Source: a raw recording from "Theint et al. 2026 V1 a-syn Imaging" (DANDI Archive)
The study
Lewy body dementias involve alpha-synuclein aggregates in cortical neurons and impaired visual perception. The authors inject primary visual cortex (V1) of Thy1-jRGECO1a mice with alpha-synuclein pre-formed fibrils, which seed aggregates, or a control solution, and image the awake mice through a cranial window over the following months.

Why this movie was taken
It is one of many recordings, at 1 to 3 months after injection, of spontaneous activity or responses to drifting gratings, made to compare neuronal activity between treatments and over time. Here the head-fixed mouse faces a black screen 3 months after injection, with no grating stimulus; the file does not say which injection it had. Two-photon imaging, upper layers of V1. jRGECO1a brightens in neurons and their processes when they fire; it does not report aggregates. Left: fluorescence, fixed contrast. Right: same field, dF/F above each pixel's 30th percentile, 0% black to +87% white; faint flickering grain is photon noise. Pixels 1.1 µm. 59.6 s excerpt, 150 frames, 0.4 s apart, each averaging 4 raw frames (10 Hz), so fast events are blurred. Rigidly aligned; motion in depth remains; bleaching uncorrected.

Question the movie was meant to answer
Which cells or processes show spontaneous calcium activity, how often, and is it isolated or shared across the field?

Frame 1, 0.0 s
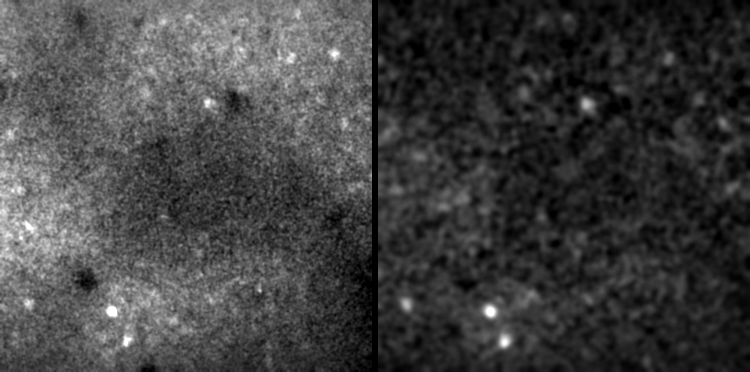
This is the upper-layer network of mouse V1, where jRGECO1a, driven by the Thy1 promoter, labels mainly excitatory pyramidal neurons. Their cell bodies, dendrites and axons weave a diffuse neuropil around unlabelled blood vessels, which are probably the round dark profiles; the dim central zone may lie under a larger surface vessel. When a neuron fires, voltage-gated channels admit calcium and the indicator brightens within tens of milliseconds; in V1 of these mice the signal then halves in about 110-180 ms as calcium is cleared (PMC6181368). With only a black screen to view, activity should come mostly from recurrent cortical input and from arousal or movement. The experiment asks whether seeded alpha-synuclein pathology alters that activity, but one recording of unknown treatment cannot answer this.

At the start only a few cells are active. Two neighbouring compact elements are far above their own baselines, and a third to one side of them and a fourth beside a vessel are moderately raised. Each is about 10 µm or more across, which fits small pyramidal somata better than dendrites cut in cross-section. The neuropil is modestly above baseline, most clearly around the pair, so some shared input may be fading or building. Several other spots are bright in raw fluorescence yet near their own baseline, through strong expression, raised resting calcium, or indicator trapped in lysosomes, as occurs in these mice (PMC6181368).

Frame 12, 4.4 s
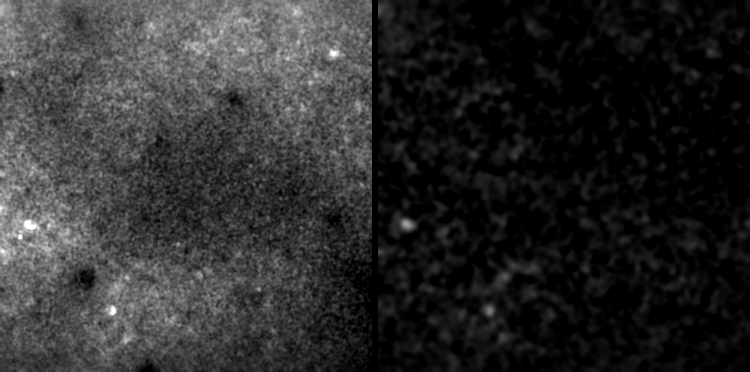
The network stays sparse, and its neighbouring pair keeps firing for about four seconds. Both members remain well above baseline from 0.0 to 4.0 s: the brighter dips briefly at 0.8 s and is otherwise strong, while its partner fluctuates more, with peaks at 2.0 and 3.2 s. Both then drop together at 4.4 s. Single-spike calcium would clear within a frame or two, so each cell was probably reloaded by repeated bursts. The overlapping activity and joint fall suggest shared drive, while their unequal fluctuations suggest two cells rather than one.

The element beside the vessel peaks at 0.4 s, is still raised at 0.8 s and is quiet by 1.6 s, as expected once firing stops and calcium is extruded. The neuropil, raised until 0.4 s, falls close to baseline by 0.8 s. One of the steadily bright spots, near the opposite edge of the dim zone, rises at 1.6 to 2.0 s and again at 4.4 s, so its strong resting fluorescence does not prevent a calcium response. Recruitment after the first second is local rather than field-wide.

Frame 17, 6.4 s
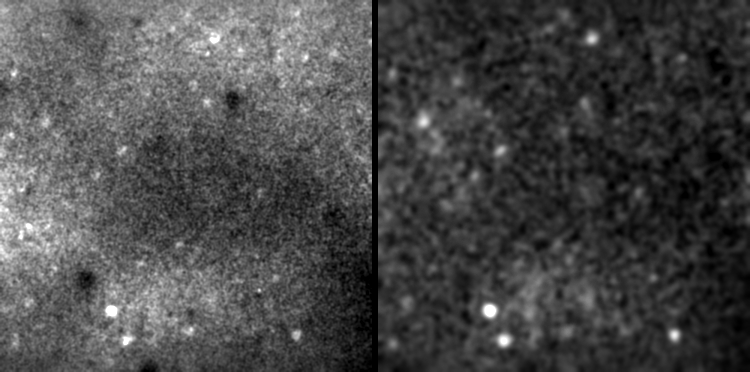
The local circuit moves from sparse firing into a brief, broad recruitment. The neighbouring pair rises together by 4.8 s, falls by 6.0 s, the partner sooner and further, and reignites together by 6.4 s. Joint onsets with unequal decay fit two nearby cells, about 40 µm apart, that share much of their input but do not fire identical trains.

At 5.6 to 6.0 s, as the pair fades, a small cluster of nearby elements and one more beyond the neighbouring vessel light up, then lose about half their signal by 6.4 s, as brief bursts would. At 6.4 s, scattered elements on several sides of the dim zone rise with the pair, and the neuropil brightens by almost a fifth within one frame, most strongly on the pair's side. This is a field-wide event, probably a volley of shared input and perhaps linked to arousal or movement. A focus change is a weaker explanation: the small fluorescent points that do not respond to calcium keep their brightness and sharpness through the step. It could be the start of a longer shared event.

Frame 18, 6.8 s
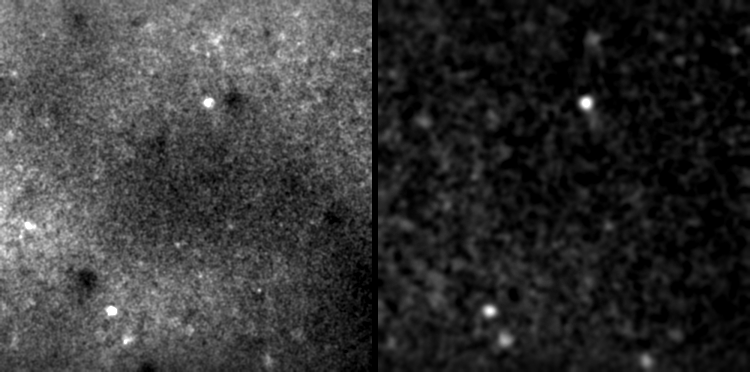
The shared rise does not build: within 0.4 s the network is returning to sparse firing, so my idea that 6.4 s might begin a longer shared event looks wrong. The neuropil falls most of the way to baseline, and the scattered elements that rose together drop to between a fifth and a half of their signal. With a half-decay of 110-180 ms in these mice (PMC6181368), that is what jRGECO1a should do when firing simply stops, so a brief volley of shared input explains the event.

Against this falling background, an element beside a vessel, only modestly raised at 6.4 s, becomes the strongest in the field. Probably one neuron has fired a burst of several spikes, with its own timing rather than the network's. Another element near the field's edge rises more modestly. The neighbouring pair stays elevated but dims in both members, consistent with calcium clearing after their joint onset, or with weaker continued firing.

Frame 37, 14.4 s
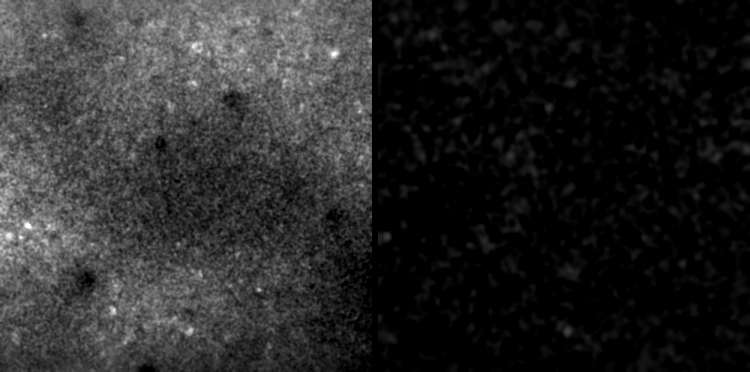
The network alternates between quiet spells and brief bursts, each recruiting a different set of elements. By 7.6 to 8.0 s the neuropil lies about a fifth below its usual level everywhere and the focal signals are gone. The recovery is abrupt: at 8.8 s the neuropil brightens across the whole field, the vessel-side element fires strongly and the one near the field's edge joins. Both persist at 9.2 s while the neighbouring pair is silent. By 10.4 s the pair is strongly active with several weaker, scattered elements, and the vessel-side element has gone quiet. A ring-like soma beyond the upper vessel fires at 11.2 s. At 13.2 s one pair member fires with a different nearby element, but its partner does not. By 14.4 s all are near baseline.

That split fits two cells with partly shared input rather than one neuron's output. Recruitment at 8.8 s comes with raised neuropil, but the bursts at 11.2 and 13.2 s do not, so fluctuating shared input may favour firing without choosing, or being required by, each cell.

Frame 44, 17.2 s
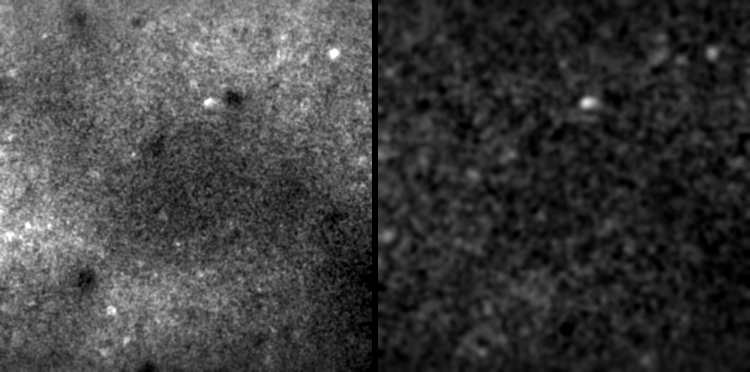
The network keeps firing sparsely, passing activity from one small set of elements to another. At 14.8 s an element just above the lower vessel brightens strongly and has mostly cleared by 15.2 s, probably a brief burst. By then an element near the upper vessel has risen, with weaker signals beyond it, and it is stronger still at 15.6 s; at 16.0 s the field is quiet again, with neuropil below baseline. The neuropil then recovers, and by 17.2 s it is raised across most of the field while the element beside the upper vessel fires strongly and another, visible since 16.8 s, is weaker. This again fits shared input that raises excitability broadly but recruits few cells.

A ring-shaped profile, a soma whose nucleus excludes the indicator, is clear at 15.2 and 15.6 s, when its calcium is about 30% above baseline, and faint at 17.2 s. Its outline fades because its calcium falls, while the surrounding fixed fluorescent points are unchanged, so this is probably a modest burst in an identifiable neuron rather than a change of plane.

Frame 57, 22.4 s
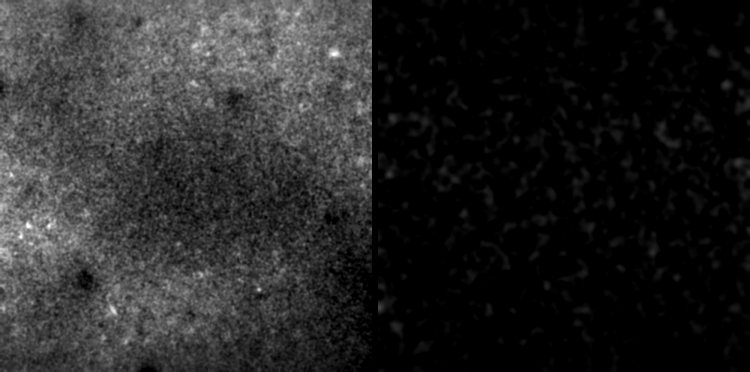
Activity keeps passing between cells and then dies out, again with no strong shared burst. The upper vessel-side element peaks at 17.6 s, and as it fades by 18.0 s the ring-like member of the neighbouring pair, near the lower vessel, fires strongly through 18.4 s, its partner only weakly. At 18.8 s it has mostly cleared and another element fires at the margin of the dim zone. A further one, near the field's lower margin and already seen firing at 13.2 s, is very strong at 19.6 s, and by 20.4 s a soma beyond the upper vessel takes over. Each probably reports a brief burst from one neuron. Several of these come with neuropil near its usual level, so a strong burst does not need a field-wide rise.

From 20.8 s only weak signals remain, and by 22.4 s nearly the whole field is below baseline. A short pause in shared input would do this. The small vessels and the fixed fluorescent points stay equally sharp, so a loss of focus is an unlikely cause of the silence.

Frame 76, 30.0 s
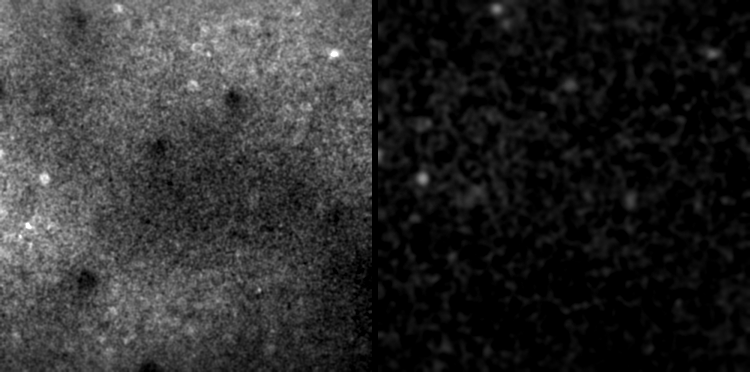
The network resumes sparse firing, and one element now dominates by being reactivated repeatedly. This element, near the field's lower margin and already active at 19.6 s, is strong from 23.2 to 24.0 s, dark by 24.8 s, strong again at 26.0 to 26.4 s, silent by 27.6 s and moderately strong at 28.8 s. One neuron is probably firing separate bursts, with calcium cleared between them. Activity therefore does not simply pass to new cells each time; some are re-recruited.

From 24.8 to 25.6 s the neuropil drops below baseline over the field and firing nearly stops. At 26.0 s the repeating element restarts together with the corner element and two others near that corner, a brief co-activation. A different element, near the steadily bright spots beside the dim zone, rises at 24.8 and 30.0 s, when the first is silent, and one at the field's upper edge fires at 29.6 s. These cells probably receive different input. Neuropil otherwise stays near baseline, so nothing here suggests a strong field-wide event.

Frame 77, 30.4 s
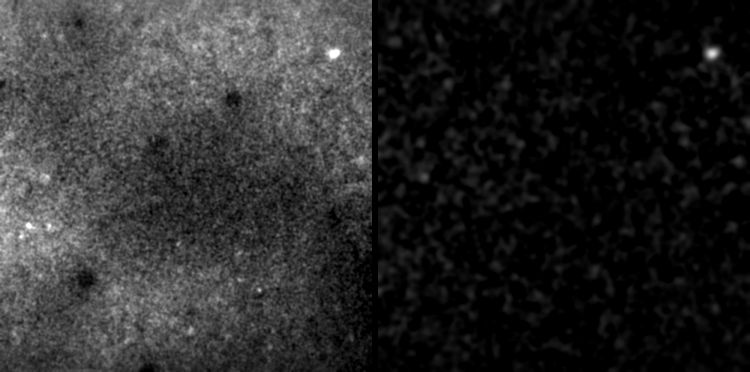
Activity moves within 0.4 s from several weakly active elements to one dominant element. The element near the field's corner, beyond the vessel at the dim zone's upper border, was only modestly raised at 30.0 s and is now far above its baseline. It is already conspicuous in raw fluorescence at 30.0 s and sits where the same element fired at 26.0 s, so this is a known neuron adding spikes and loading more calcium, not a new structure entering view.

The element near the steadily bright spots fades but keeps a faint residue, as expected if its burst ended and calcium is still being extruded. Weaker elements elsewhere disappear with it, while the neuropil shows no field-wide rise, so the strong firing is isolated. Ring-like profiles that were faintly clear at 30.0 s are harder to see, but in single noisy frames this says little: fixed fluorescent points and the main vessels keep their sharpness, which argues against a shift in depth behind the handover.

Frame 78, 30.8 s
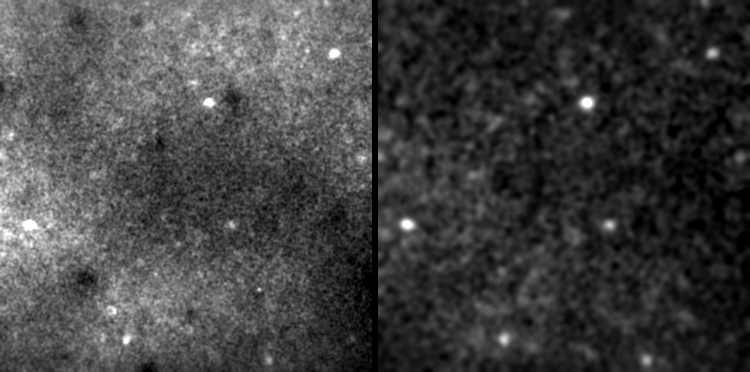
The network moves from one dominant element to near-synchronous firing at widely separated sites. Strong signals appear beside the vessel at the dim zone's upper border and in one of the steadily bright spots, with others inside the dim zone, near the lower vessel and at the field's edge. Neuropil rises by about a fifth within 0.4 s across the whole field, most in its lower half. A volley of shared input, perhaps linked to arousal or movement, could recruit these neurons so quickly, so the isolation I described at 30.4 s was short-lived.

The corner element dims slightly but stays raised, so it is probably still firing. Near the lower vessel, both members of the neighbouring pair return after a long silence: the partner is already strong, and the ring-like soma brightens to a clear hollow ring about 30% above its baseline. Its ring reappears because calcium is rising in the cytoplasm around an indicator-poor nucleus. The fixed fluorescent points do not brighten with the neuropil, so refocusing does not explain the event.

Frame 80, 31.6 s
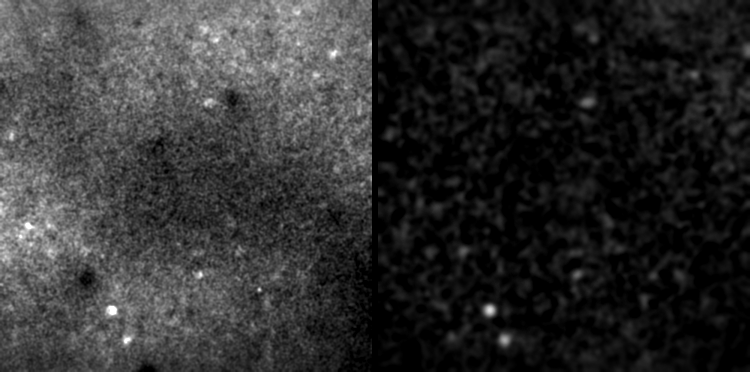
The widespread activity collapses within 0.4 s, and firing concentrates in the two neighbours near the lower vessel. The ring-like soma, modestly raised at 30.8 s, is far above baseline by 31.2 s, while its already active partner brightens further. Both then dim together but stay raised at 31.6 s, as expected if each fired a burst and calcium is now being extruded. Their near-joint peak suggests shared local input, while the partner's earlier start and their separation argue that they are two cells.

The distant elements behave differently: the one beside the upper vessel falls by more than half between 30.8 and 31.2 s and then lingers at a moderate level, the bright spot's response halves, and neuropil returns to about its usual level. These losses are no faster than jRGECO1a's known decay in these mice (110-180 ms to half; PMC6181368), so a shared volley that simply ended fits them well. The soma's dark centre fills in as it peaks, but its whole profile has reached the top of the display range, so the apparent filling carries no information about the plane or the nucleus.

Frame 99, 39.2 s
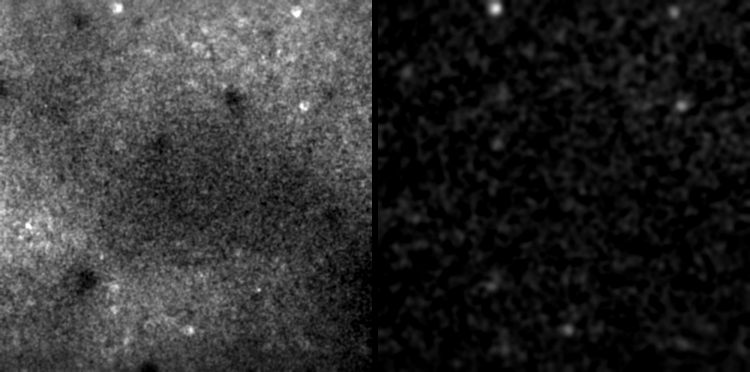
The network sustains firing in one local pair, falls into its deepest silence so far, then shows diffuse neuropil activity with little focal firing. The two neighbours near the lower vessel both weaken at 32.0 s; the ring-like soma recovers by 32.8 s and its partner by 33.6 s, and both are strong at 34.0 s, so repeated spiking reloaded their calcium and my "burst" reading at 31.6 s was too short. By 35.2 s the partner is silent while the soma lingers, again suggesting separate cells with partly shared input.

At 35.2 s a ring-like soma beyond the upper vessel fires with weaker neighbours while neuropil is already below baseline. From 35.6 to 36.4 s all focal firing stops and the neuropil sinks to about a fifth below its usual level everywhere, probably a pause in shared input. It rebounds within 0.4 s at 36.8 s, and neuropil is again raised at 38.0 s, yet focal signals are weak. Neuropil may then report axons and dendrites of cells outside this plane. Fixed fluorescent points stay sharp throughout, so focus is unlikely to explain this. By 39.2 s neuropil is back near its usual level, and sparse firing resumes in a few widely separated elements.

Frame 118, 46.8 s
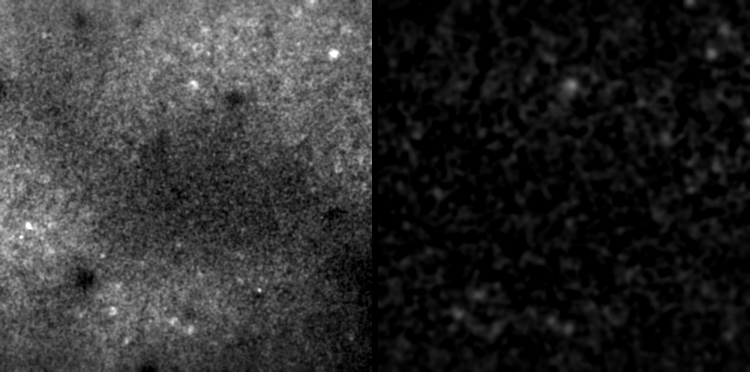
The network fires briefly, falls into a quiet spell, then resumes sparse firing and re-recruits some of the same elements. The repeatedly active element near the lower margin is strong at 39.6 to 40.0 s and faint by 40.4 s. By 41.6 s the neuropil is below baseline across most of the field, and at 42.0 s it is lowest, almost a fifth below its usual level. Vessels and fixed fluorescent points remain visible, so a pause in shared input is more likely than loss of focus.

The corner element fires first, at 42.4 to 42.8 s, while most of the field is still dim. By 43.2 s the neuropil recovers and an edge element active at 39.2 s is raised again. At 44.4 s neuropil is raised, mainly beyond the upper vessel, where a few elements light up weakly, probably sharing local input. The lower-margin element rises with them, is strongest at 44.8 s and stays high to 45.6 s, after the neuropil has fallen, which points to continued bursts of its own; only a faint residue remains at 46.8 s. The corner element is moderately active from 46.0 s, and another near the upper vessel by 46.8 s.

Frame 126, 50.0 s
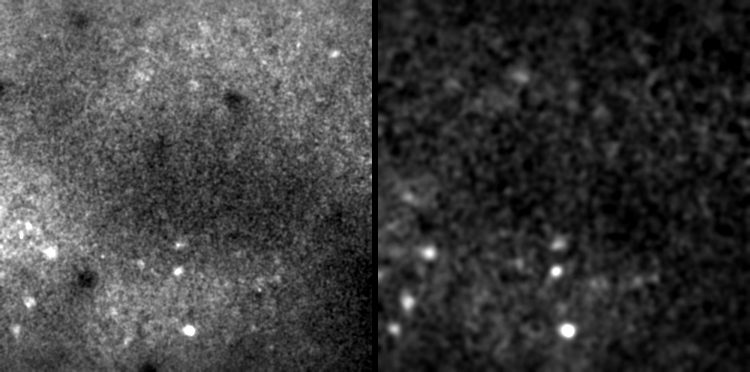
After about two seconds of near silence, the network recruits several neurons together, the clearest local co-activation so far. Until 49.2 s only single elements rise, the strongest being the corner element, which is nearly back to baseline by 49.6 s. At that point four elements on the lower-vessel side of the dim zone are rising at once. By 50.0 s three of them have brightened sharply, and two more beyond the vessel have joined.

Neuropil climbs with them over two frames, more in that half of the field, while the far side shows a weaker, diffuse rise. A volley of shared input to this patch, perhaps linked to arousal or movement, would explain a build-up over successive frames as further spikes load calcium. Here neuropil and strong firing coincide, so their link is real at times but local.

The strongest element is the one that fired repeatedly before and was already visible at 46.8 s, the main vessels stay in place, and the fixed fluorescent points keep their brightness, all of which favour calcium over a shift of plane.

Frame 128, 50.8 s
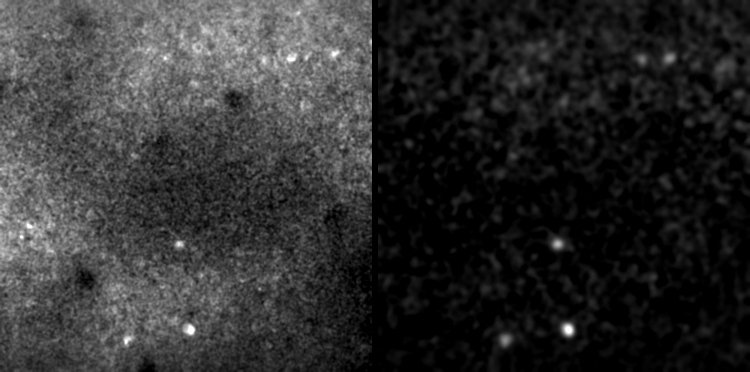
The local co-activation breaks up within 0.4 s, leaving a few elements that keep firing. The strongest, on the lower-vessel side of the dim zone, stays near its peak through 50.8 s, and another at the zone's margin holds nearly steady; since calcium signals here halve in under 200 ms, both must still be spiking. By contrast, the element beside that steady one drops by nearly nine tenths by 50.4 s, the two beyond the vessel fade, and neuropil falls to or below baseline across most of this patch.

So sharp a loss is expected when firing stops: a half-decay of 110-180 ms (PMC6181368) leaves roughly a tenth to a fifth of the signal after one frame. Neighbouring cells recruited by the same volley therefore differ mainly in how long each goes on firing.

Firing also starts elsewhere: one member of the long-active neighbouring pair rises as the group collapses, without its ring-like companion, and two neighbours beyond the upper vessel, toward the corner, rise moderately at 50.8 s. These are probably separate bursts.

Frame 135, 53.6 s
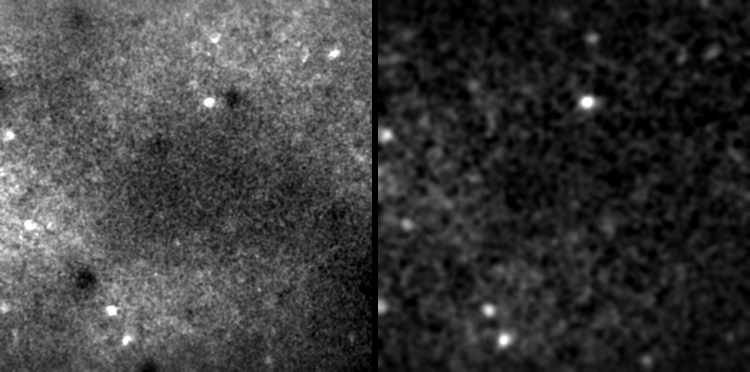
The network falls almost silent, then recruits widely separated neurons together, one of the broadest co-activations so far. The strongest element of the earlier group drops to faint by 51.2 s, so its sustained firing has ended, and at 51.6 s neuropil is below baseline nearly everywhere. A pause in shared input would explain this.

Recovery begins with scattered weak signals, including the dim-zone margin element at 52.0 s, and two moderate ones on the lower-vessel side at 52.8 s that are gone by 53.2 s. Neuropil then rises, and the elements beside the upper vessel and in the corner begin to brighten. By 53.6 s the upper-vessel element is very strong, both members of the neighbouring pair near the lower vessel fire strongly from rest, two elements at the field's edge and one of the steadily bright spots have joined, and neuropil climbs further, mostly on their side. Shared input, perhaps from arousal, fits this sequence. The main vessels stay in place and the fixed fluorescent points do not change, so refocusing is unlikely to account for the last jump.

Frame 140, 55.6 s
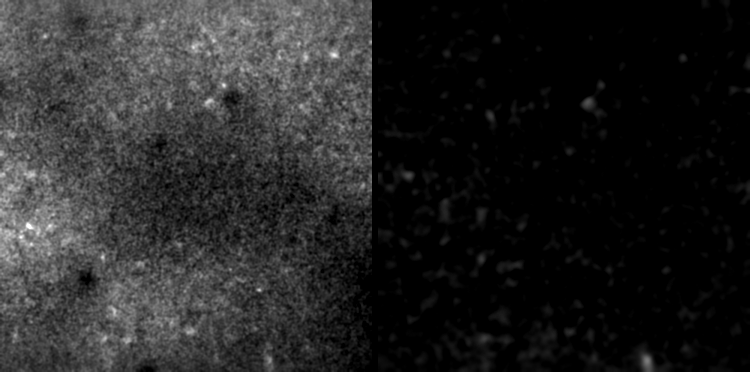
The broad co-activation splits into separately timed bursts, then nearly everything falls silent. The neighbouring pair near the lower vessel stays strong through 54.8 s, although neuropil drops to about baseline at 54.0 to 54.4 s, so its continued spiking does not need raised neuropil. Both dim at 55.2 s and are silent by 55.6 s, as expected when firing stops and calcium is extruded.

The element beside the upper vessel instead dims at 54.0 to 54.4 s and is very strong again at 54.8 and 55.2 s, reloaded by a second burst. Meanwhile the corner element and others between it and the upper vessel fire at 54.4 to 54.8 s, neuropil recovers, and an element at the field's lower margin rises. Shared input may have started this event at 53.6 s, but local drive probably set when and how long each neuron fired.

By 55.6 s neuropil is below baseline almost everywhere and only that margin element stays clearly raised. The upper element drops to about a quarter of its signal in one frame, which is ordinary for jRGECO1a in these mice, so a pause in input is sufficient.

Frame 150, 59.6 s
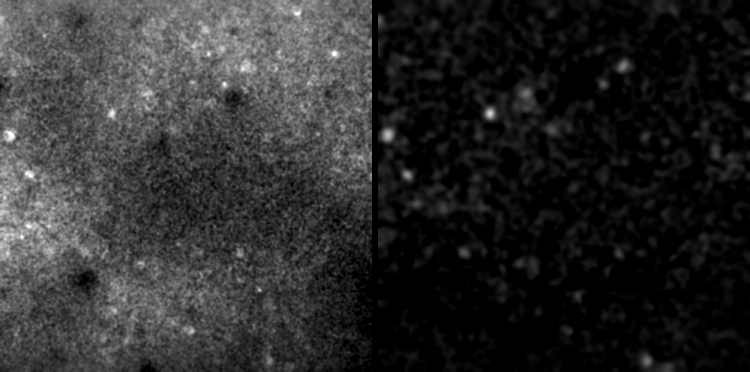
The network recovers from its quiet spell through changing combinations of the same elements, ending the recording sparsely active. Neuropil lifts by 56.4 s as the element beside the upper vessel, one at the field's edge and several at its lower margin activate. At 56.8 s a largely different, widely scattered set is active, including two neighbours outside the dim zone, then most fade by 57.6 s. At 58.0 s the neuropil sinks again, almost a fifth below its usual level, with no focal firing. A short volley of shared input followed by a pause fits this turnover.

Firing then becomes more local: an element near the lower vessel, active at 56.8 s, is strong at 58.4 s and stronger at 58.8 s, probably from repeated spikes. The two neighbours now separate, one active at 58.8 s and the other at 59.6 s, so common drive does not fix their timing. The edge element also returns at 59.6 s.

Across the minute, activity is mostly sparse and re-recruiting, punctuated by brief co-activation and by abrupt field-wide silences. Averaging over 0.4 s merges bursts, so episodes can be counted but not spikes.

